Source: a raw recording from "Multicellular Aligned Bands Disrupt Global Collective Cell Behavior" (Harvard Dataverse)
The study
The authors confine primary pig aortic valve interstitial cells to small circular collagen islands, microcontact-printed on soft polyacrylamide gels (about 20 kPa), and study how the cells organise and behave as a group.

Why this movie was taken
It is one of several time-lapses of untreated islands, made to follow cells over about a day. Cell type is inferred from the paper; the file is unlabelled. The island is nominally 400 µm across. Grey is phase contrast; red is the authors' overlay, inferred to be propidium iodide (nuclei of dead cells), applied at the start. Red is uncalibrated and changes across the whole experiment, so fading does not show recovery or clearance. 50 frames; 30 min per frame (0 to about 24.5 h) and about 1 µm per pixel are inferred. Culture age at the start is unknown; no stimulus is recorded. The crop follows the island; any black margins lie outside the camera field. Grey is divided by each frame's median; abrupt whole-frame focus or shading changes are artefacts.

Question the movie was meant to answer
How do the shape, arrangement, movement and survival of cells on a confined island change, if at all, over about a day, and where on the island?

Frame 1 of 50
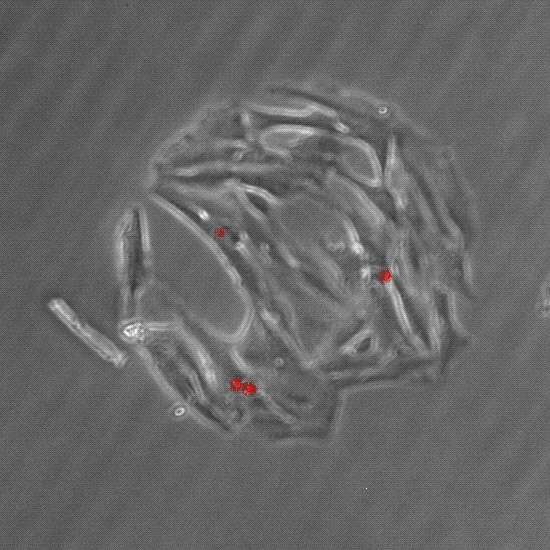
Valve interstitial cells are the fibroblast-like cells that maintain the aortic leaflet's matrix. They grip collagen through integrins and pull on it with actomyosin, and they can become more contractile, myofibroblast-like cells. Here collagen is printed only on the disc, so cells should find little to hold on the surrounding gel. Each cell's pull is balanced by the compliant gel and by its neighbours, and in other confined contractile sheets stress varies between edge and interior. The movie asks whether this untreated group keeps its arrangement and survives over a day.

At the start the cells are already spread, elongated and crowded into a mostly continuous group. Those along the upper and right margins curve with the boundary, while many interior cells share an oblique axis, so the group already has local alignment. Coverage is incomplete: a large cell-free gap lies inside the left margin, bordered by a smooth, concave cell edge, and the lower right margin is cut back into straight segments between corners. Such edges probably mark cells under tension between anchorage points, though force is not measured here. Propidium iodide marks about four nuclei, two of them adjacent near the lower margin, so a few cells had probably lost membrane integrity by the time of staining. The compact, bright body at the left margin is unlabelled; it could be a rounded cell or debris.

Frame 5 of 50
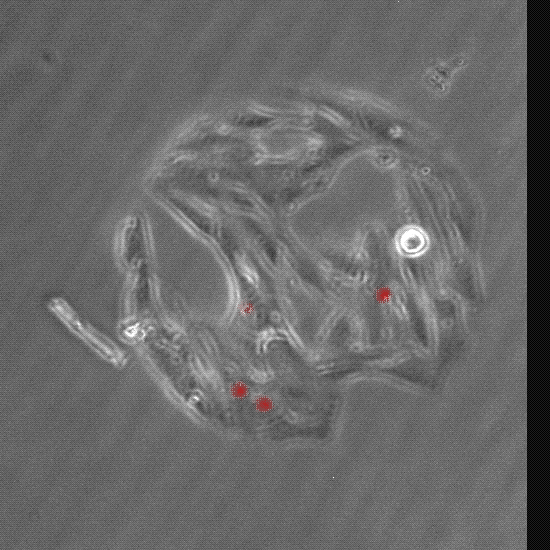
The interior of the group has torn open into a second large gap in the upper right. Two small openings there merged within the first hour as the strip of cells between them drew away and a process closing off the upper one retracted, and the gap has changed little since. Its smooth, concave upper border suggests that cells lost a contact or foothold and tension drew the rest back, though cells simply crawling apart is also possible. The left gap has narrowed slightly, mainly at its lower end, as cells move in, while the lower right margin has bowed inward between corners that still hold.

One propidium iodide-marked nucleus slid steadily along the left gap's edge, about 80 µm in 2 h, and the lower pair has separated by about 27 µm. Dead nuclei cannot crawl, so living neighbours are probably carrying or engulfing them.

Beside the new gap, a bright, spherical cell appears where a spindle-shaped cell lay half an hour earlier. Rounding for mitosis is likely, but detachment is possible; two daughters would settle it. No new label does not prove survival, because the dye was applied at the start.

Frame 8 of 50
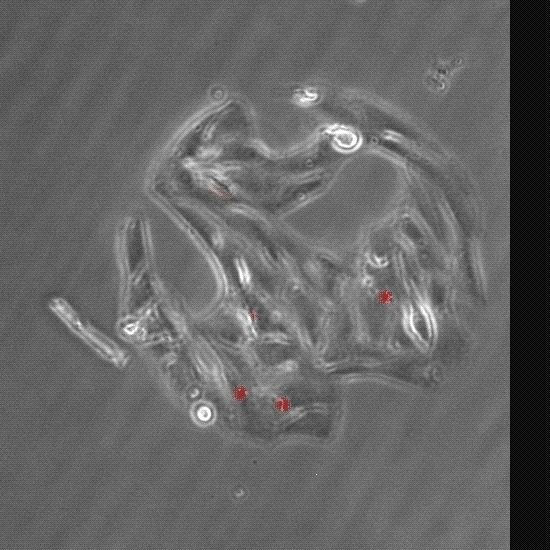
The top of the group has torn at its margin. Within half an hour the arc of cells there parted, and a notch then widened between a peak of cells on the left and the drawn-back tissue on the right. The smooth, concave floor suggests that a contact or adhesion failed and contractile cells recoiled from it. Unequal pull from migration could also do this. A compact, bright body sits at the notch's outer edge, apart from the torn cells; it may be a shed cell or fragment. A thinning strand now separates the notch from the upper right gap, where cells have drawn into a taut-looking arc. At that strand's apex, a retracting process gave way to a rounded cell within half an hour, probably losing adhesion or entering mitosis.

The earlier sphere vanished within half an hour without a clear daughter pair, so mitosis is unconfirmed; it may have respread or detached. Another cell or body has rounded at the lower left margin. Meanwhile the left gap's inner edge has advanced, so cells are still covering space. The lower propidium iodide-marked nuclei have separated further, consistent with transport by neighbours. The faint upper-left label does not establish a new death.

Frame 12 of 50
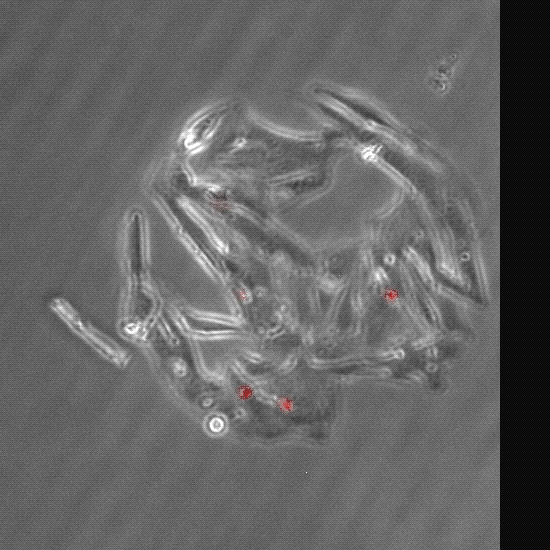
The island is still dividing as it reorganises. At its lower right, a bright, plump cell became two touching spheres within half an hour, and by the next frame the pair was flattening and lengthening. This is the best evidence of mitosis so far: cells loosen their grip on matrix to divide (PMC10104879), and the probable daughters soon regain it. A second cell rounded at the upper left margin, then turned ragged and began respreading. That could be another division, but no clean pair is visible. The rounded cell at the strand's apex flattened within half an hour, so it probably regained adhesion. The bright, irregular body from the notch's outer edge has meanwhile slid to that apex at about 40 µm/h, probably a small cell or fragment moving over its neighbours.

The torn strand has held: cells have advanced into the top notch, making it shallower and thickening the tissue between it and the upper right gap. Elsewhere, contacts are loosening. The left gap's curved inner edge has straightened, its lower end has reopened, and a smaller opening has formed below narrow bridging cells, probably as they contract into cords. The propidium iodide-marked nucleus beside this gap has shifted back upward, again consistent with passive transport.

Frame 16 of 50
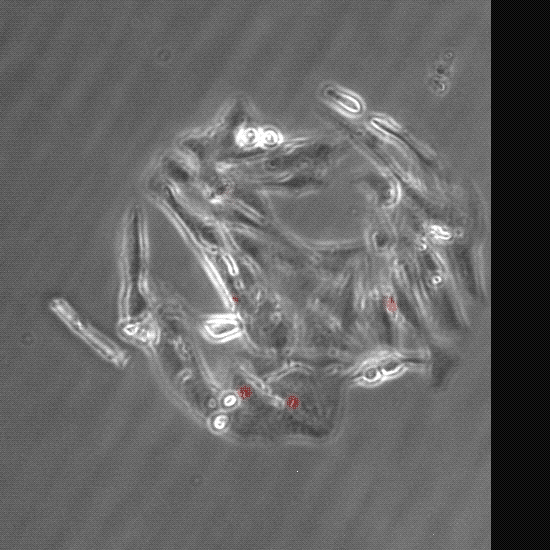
Division continues, and it clusters at the margin. At the upper right edge, a spindle-shaped cell shortened and brightened, became two touching spheres within half an hour, and by the next frame the pair had lengthened end to end along the boundary. This is a clear mitosis, with daughters beginning to elongate along the edge. A second probable pair has just appeared in the top notch. At the lower right, another cell drew in to a bean-shaped, bright body and now looks like a two-lobed spindle; it could be two daughters or one cell still rounding.

Elsewhere contraction prevails. The bridge across the left gap lost its outer foothold and shortened into a compact, thick cell, merging the two openings. The bright, irregular body at the upper right gap's apex travelled about 80 µm farther down its right side within an hour, then stalled near the margin. Its continuous path suits a loosely held cell or fragment carried by, or crawling over, its neighbours.

Two unlabelled spheres at the lower left, one of them round for hours, have not flattened for over an hour, arguing against daughters; they may be detached or dying cells.

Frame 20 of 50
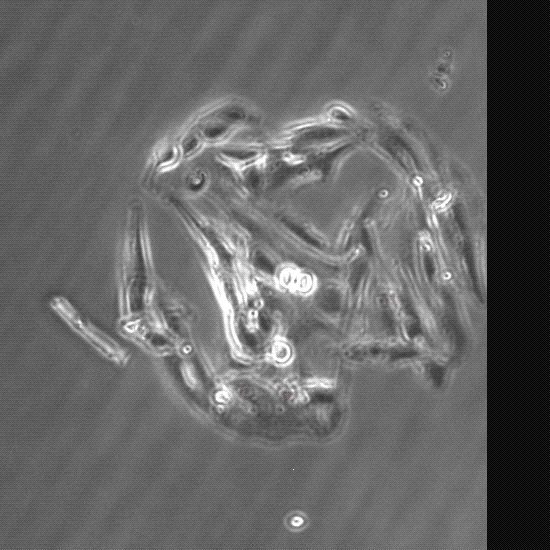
Division continues and now reaches the interior. Near the centre, a cell that had drawn in and lifted its edges became two bright, touching spheres within half an hour, a probable mitosis, so the earlier clustering at the margin was partly a short sampling effect. The pair in the top notch flattened back into the tissue within half an hour, supporting division. The two-lobed cell at the lower right gathered into one bright body, split about an hour later, and only then flattened.

The upper right daughters have fared unequally. One flattened along the margin, while the outer one shortened to an oval, hung from the edge by a tapering stalk, and was drawn back to the margin only after about two hours, so regaining adhesion can be slow where collagen ends. At the top, the projecting peak folded into an arc of boundary-aligned cells. A cell that rounded inside the upper right gap was probably the one that then spread along its lower right border, helping narrow the gap. The thick cell at the left gap's edge rounded, then lengthened; its fate is unclear, but the cord there now extends farther down.

One of the two lower left spheres is no longer distinct, and a small round body lies off the island; detachment is possible. The fading propidium iodide is uninformative.

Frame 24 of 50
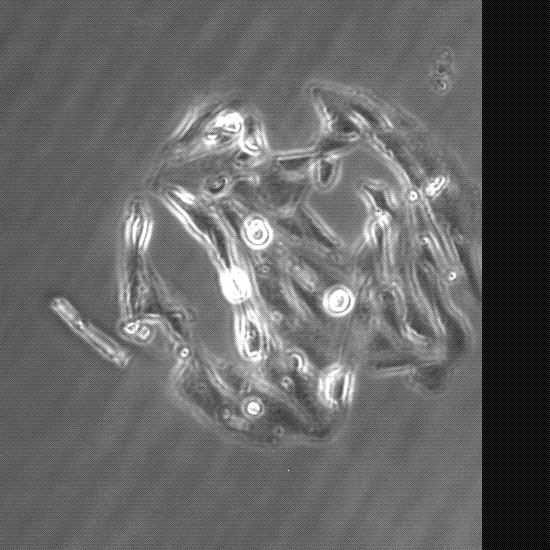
The interior is now dividing repeatedly. The central pair began respreading within half an hour, confirming that division, while a second pair appeared beside it; both had flattened half an hour after that. The bright sphere near the cord's lower end also elongated, split in two and respread, another clear mitosis. Two newly rounded interior cells are probably entering division. Cells along the left gap have gathered into the cord, and the gap has widened by about a third. The bulge on the cord could be mitotic rounding or contraction.

The top margin's repair was temporary: the boundary-aligned arc parted within half an hour, leaving fine threads across the reopened notch, probably retraction fibres. These vanished as the notch widened, leaving a narrow strand beside the upper right gap. A thickened, bright cell stood on the notch's left side as soon as the tear appeared, and a clear pair followed there an hour later. Tearing and mitotic rounding therefore cannot be put in order; cells that lose adhesion also round and leave retraction fibres (PMC10165398). The persistent lower left sphere has shifted without flattening, again suggesting a dying or loosely attached cell.

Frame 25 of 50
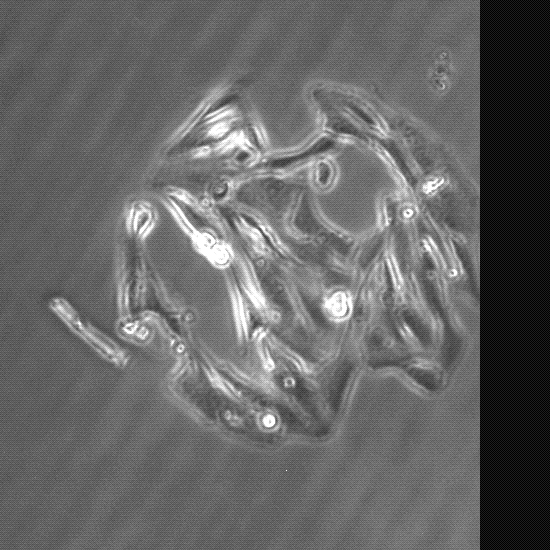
The island is still dividing, and the cord's bulge now looks mitotic rather than purely contractile: within half an hour, two touching spheres lie along the cord's axis. They sit farther up than the bulge did, so the dividing cell was probably pulled along the cord as its grip loosened. However, the neighbouring interior sphere has also vanished, leaving two parallel, spindle-like bodies that are probably its daughters respreading, and the two origins could be swapped. The other interior sphere is still round but now lobed, perhaps starting cytokinesis or blebbing.

The pair beside the top notch has flattened into elongated cells, supporting that division. The strand between notch and upper right gap has held, thickening into a smooth arc that looks tensioned, while the gap has opened upward behind it. At the lower right, a thick margin cell has spread into a flat sheet. The persistent lower left sphere drifted again without flattening, so it remains poorly attached.

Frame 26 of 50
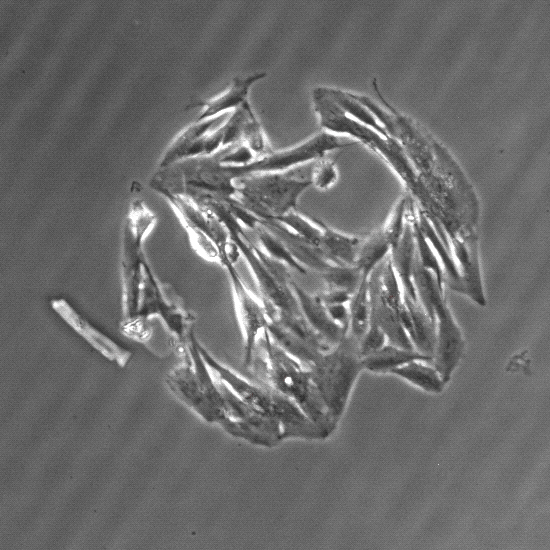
The recent dividers are regaining their grip while the group holds its shape. Of the pair on the cord, one body has lengthened along it and the other is smaller but still compact, which fits daughters respreading at different rates. The lobed interior sphere is gone, and small, flat, closely apposed cells lie in its place. They are probably its daughters, although the split was not seen and detachment remains possible.

The persistent lower left sphere has also disappeared, with no obvious spreading pair, and a bright body on the upper right margin has gone too. The view and focus changed abruptly, loose debris differs, and two sibling islands change focus at the same point, so the whole experiment was probably interrupted and refocused. Poorly attached material may have been washed away, and the true interval may be longer than half an hour. Cell thickness therefore cannot be compared safely.

The strand below the top notch has survived and is now resolved as long, spindle-shaped tissue anchored at both ends, so its adhesions still bear load. The pointed cell at the right margin was previously outside the field, so it is not evidence of a new tear.

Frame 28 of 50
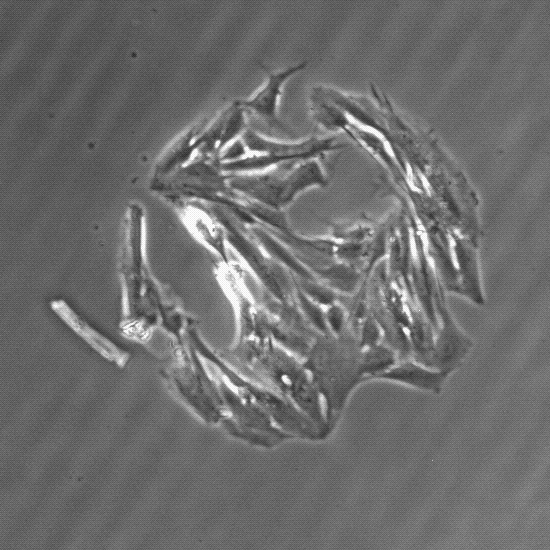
The balance has shifted from division to spreading, with no clear new mitotic pair. At the left side of the top notch, a pointed protrusion became, within the last half hour, a whole cell leaning out of the peak, its tip reaching past the island's edge toward the opposite arm. A thin concave sheet spread above the strand, probably from neighbours re-covering collagen. The strand itself thinned to a taper, so the barrier to the upper right gap is being rebuilt rather than secure.

Inside that gap, the round body flattened against its neighbours and then stretched into an angular cell end, suggesting renewed adhesion. The lower right border became ragged, with thin protrusions that are probably lamellipodia advancing inward. The knobbed cell on the left margin also lengthened along the boundary.

The cord is the exception: both bodies remain bright and thick, and the smaller one turned lumpy and shifted downward. They have not flattened like earlier daughters, which weakens my respreading interpretation; contraction, blebbing or injury are possible, though focus may exaggerate their brightness.

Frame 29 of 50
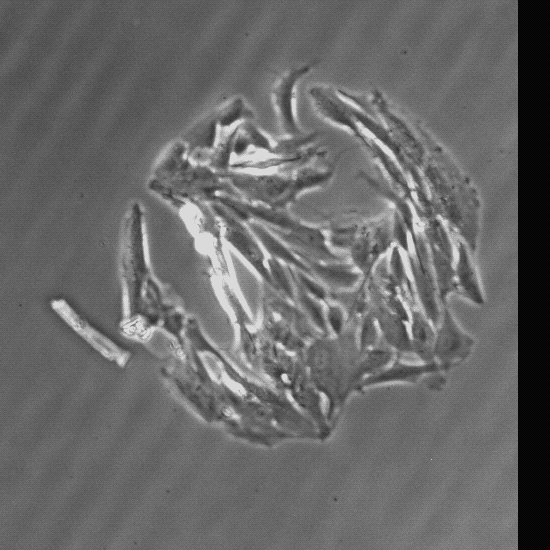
Contacts are failing again while other edges keep spreading, so the rebuilding did not last. At the top notch, the cell that had leaned out past the edge has pulled free of the left peak and become a narrow crescent, still joined to tissue near the strand. Its neighbour contact probably gave way as it contracted or migrated. The strand's tapered tip has shortened and frayed, leaving only faint threads, probably retraction fibres, so the barrier to the upper right gap is failing.

The cord has also split from the interior, opening a slit along its inner side. Two thick bodies now touch near its upper end, where one lay before; rearrangement of the earlier pair is as plausible as a new division.

By contrast, a thin sheet has advanced from the upper right gap's lower border and a slender process enters from its right side, probably by protrusion onto free collagen. At the lower right corner, a cell end has become ragged, suggesting weakened adhesion. The field and focus shifted, so thickness remains uncertain.

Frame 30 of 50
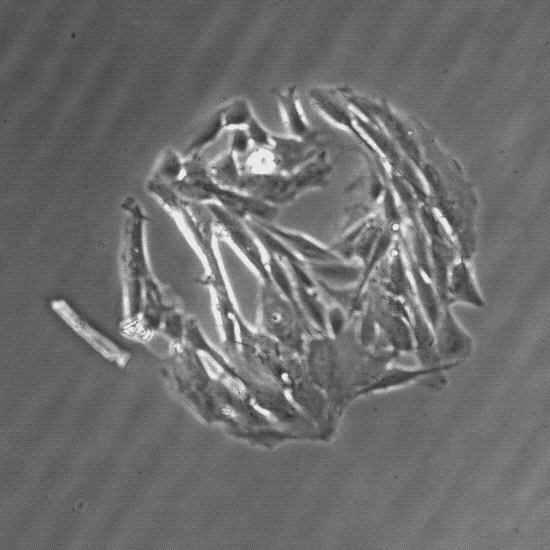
The cord's two thick bodies have flattened within half an hour, leaving slender, aligned strands. That fits daughters or contracted cells respreading, and makes the injury I raised earlier less likely, though detachment is not excluded. The cord has not rejoined the interior: the slit beside it has widened and lengthened upward, as expected if cells narrow into tensioned cords.

Beside the top notch, a thick, spindle-shaped cell has become a bright sphere, probably entering mitosis; daughters would confirm it. The freed crescent cell has shortened toward its remaining attachment and ends in two prongs, so it lost its outer reach rather than finding a new foothold.

The sheet advancing from the upper right gap's lower border has partly drawn back into oblique ridges, reopening space at its left, so new protrusions there are not yet securely anchored. At the lower right, the margin cell has narrowed into a long spindle spanning its corners, still attached. The two small spheres on the right may be blebs or debris, not cells dividing.

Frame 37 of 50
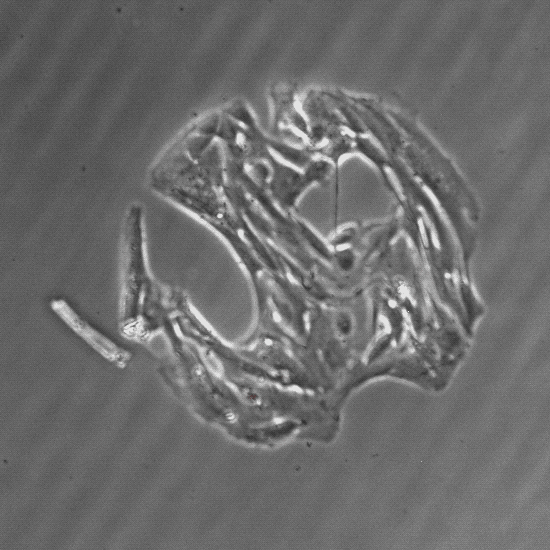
The cells are shedding overstretched bridges, and the group now rests on smooth concave edges. Within half an hour, the slender cord at the left gap gave way and drew back to its ends, merging gap and slit into one opening that has since stayed stable. That weakens my respreading reading: the cord was probably thinning toward failure.

Cells spread across much of the upper right gap over about an hour and a half, but the cover did not last. The last bridging cell narrowed to a spindle, then to a single straight thread, probably a tether left as its body recoiled. The margin cell spanning the lower right corners also let go, leaving a deep arch whose two footholds still hold.

Division worked the other way at the top: two touching spheres on the notch's right side, a clear mitosis, respread within an hour and narrowed the notch to a slit. The earlier sphere left of the notch flattened without a clear pair; a second sphere nearby lasted at least an hour, then shrank to a small ring, fate unknown.

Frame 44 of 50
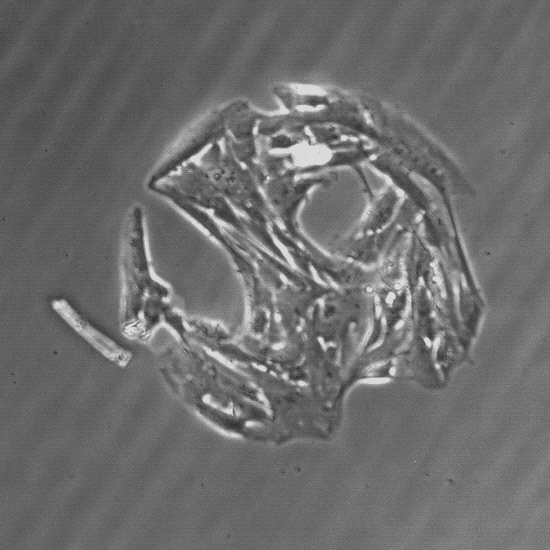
The group has almost re-closed its top margin, leaving a shallow notch, and entered another burst of rounding. Cells pushed up through the notch's slit, and one spread along the boundary as a thick spindle. It rounded, then within half an hour flattened into a dark spindle edged by bright halos, so no separate daughters can be claimed. Above the upper right gap, another cell rounded and has just lengthened, consistent with anaphase or cytokinesis, though separate daughters cannot be made out. A cell at the lower right arch also rounded, then flattened along its edge; no pair was seen.

The upper right gap first shrank to a small, round opening as sheets advanced from its right and lower borders. Cells there then narrowed into a strand with a second opening behind it, and the main gap re-expanded before a thin sheet partly refilled the side opening. Protrusion still gains ground faster than contractile cells can hold it. The tether lasted at least half an hour more, then lost its lower end.

The left gap's lower border is now ragged and has advanced, probably lamellipodial, taking roughly a quarter of the gap, while the right margin has drawn straight between two footholds.

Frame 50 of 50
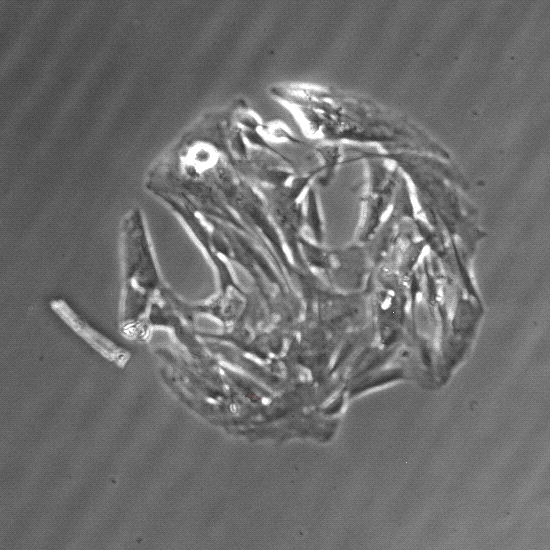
The group ends the day still rounding, tearing and re-covering collagen. The bright cell above the upper right gap flattened within half an hour into two closely apposed bodies, probably daughters. A cell at the gap's right border then rounded, broadened and respread within about an hour and a half, probably another mitosis. The cell rounded at the upper left margin is different: it has stayed round for about an hour and a half without a lasting pair, so delayed division or weakening adhesion are both possible.

The top margin's near-closure failed: a cell rounded beside the remaining notch, then a cleft cut inward between compact, bright bodies, briefly joined by a thread. Mitotic loosening or simple loss of adhesion could explain this order, which does not prove cause.

Protrusion is winning elsewhere. Cells advancing from below halved the left gap and others bulged past the formerly straight right margin. Thin sheets covered most of the upper right gap for about an hour and a half, but they drew back at the end, leaving it a narrower oval. Most cells therefore remain attached and active, but the day's arrangement is continual turnover, without stable closure; the faint propidium iodide cannot reveal late deaths.

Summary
Valve interstitial cells hold this island together by gripping the printed collagen and pulling on one another. Over about 24.5 h the group kept its disc-shaped territory while its internal arrangement turned over. Contacts failed first: the upper right gap opened within about 1 h and the top margin tore by 2.5 h, leaving smooth, concave edges that suggest tension, though force was not measured. From about 4 to 12 h cells rounded, split and respread, first mainly at the margin and then in the interior, with another clear division near 17 h and probable ones near 21.5 h and 23 h. Dividing cells usually regained adhesion within an hour or so, but one daughter at the upper right edge took about two. Meanwhile sheets and elongated cells re-covered bare collagen, often only briefly. The cord beside the left gap thinned and broke by 15 h; the gap it had divided was largest just after that and was then reduced to about a third by cells advancing late in the day. The top margin had nearly closed by 21.5 h but was cleft again by the end. Protrusion, contraction and division thus kept remaking the same gaps.

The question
The movie answers the question partly. Shape and arrangement are clear: the outline persisted, margin cells stayed mostly boundary-aligned, and interior cells often kept an oblique axis, while gaps at the left, top and upper right changed repeatedly (frames 1, 16, 30 and 50). Movement was mostly local spreading, retraction and rearrangement, without obvious whole-island rotation, although cells were not tracked. Divisions occurred at both edge and interior (frames 9, 15, 20 and 22). Survival is poorly answered: most cells remained attached and many stayed active, but propidium iodide marked about four nuclei at the start and had faded here, as in two sibling islands, by about 10 h, so later deaths are invisible. One island, with a probable interruption near frame 26 that the siblings share, cannot establish a regional pattern. Those siblings also contained rounding cells but stayed more fully covered, so this island's large gaps are not the rule.

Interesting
1. Mitotic rounding may weaken contacts at the margin. Rounding preceded the final top cleft, but at the tear near 10 h a thickened cell and the tear appeared together, and the clear pair came only at 11 h. In other cell types, mitotic cells loosen from matrix yet hold neighbours more strongly (PMC10104879), so lost matrix grip is likelier than lost neighbour contact, and detaching cells round too (PMC10165398). Confidence is low. Pausing cells before mitosis, with traction and adhesion imaging across many islands, would test whether tears become rarer.

2. Division may follow local tension or cell shape. Daughters lay end to end along the upper right edge by 7.5 h, and a probable pair lay along the cord at 12 h. Confidence is low to moderate, because few divisions were resolved. Spindle angles could be compared with prior cell shape and measured stress, with and without mild myosin inhibition.

3. Living cells probably move dead neighbours. The adjacent propidium iodide-marked nuclei were about 27 µm apart by 2 h and about 50 µm by 4 h, and another slid about 80 µm along the left gap in 2 h. Confidence in passive transport is moderate; engulfment is only a guess. Membrane-labelled cells, confocal imaging and a pH-sensitive dye on the dead cells would distinguish dragging from engulfment.

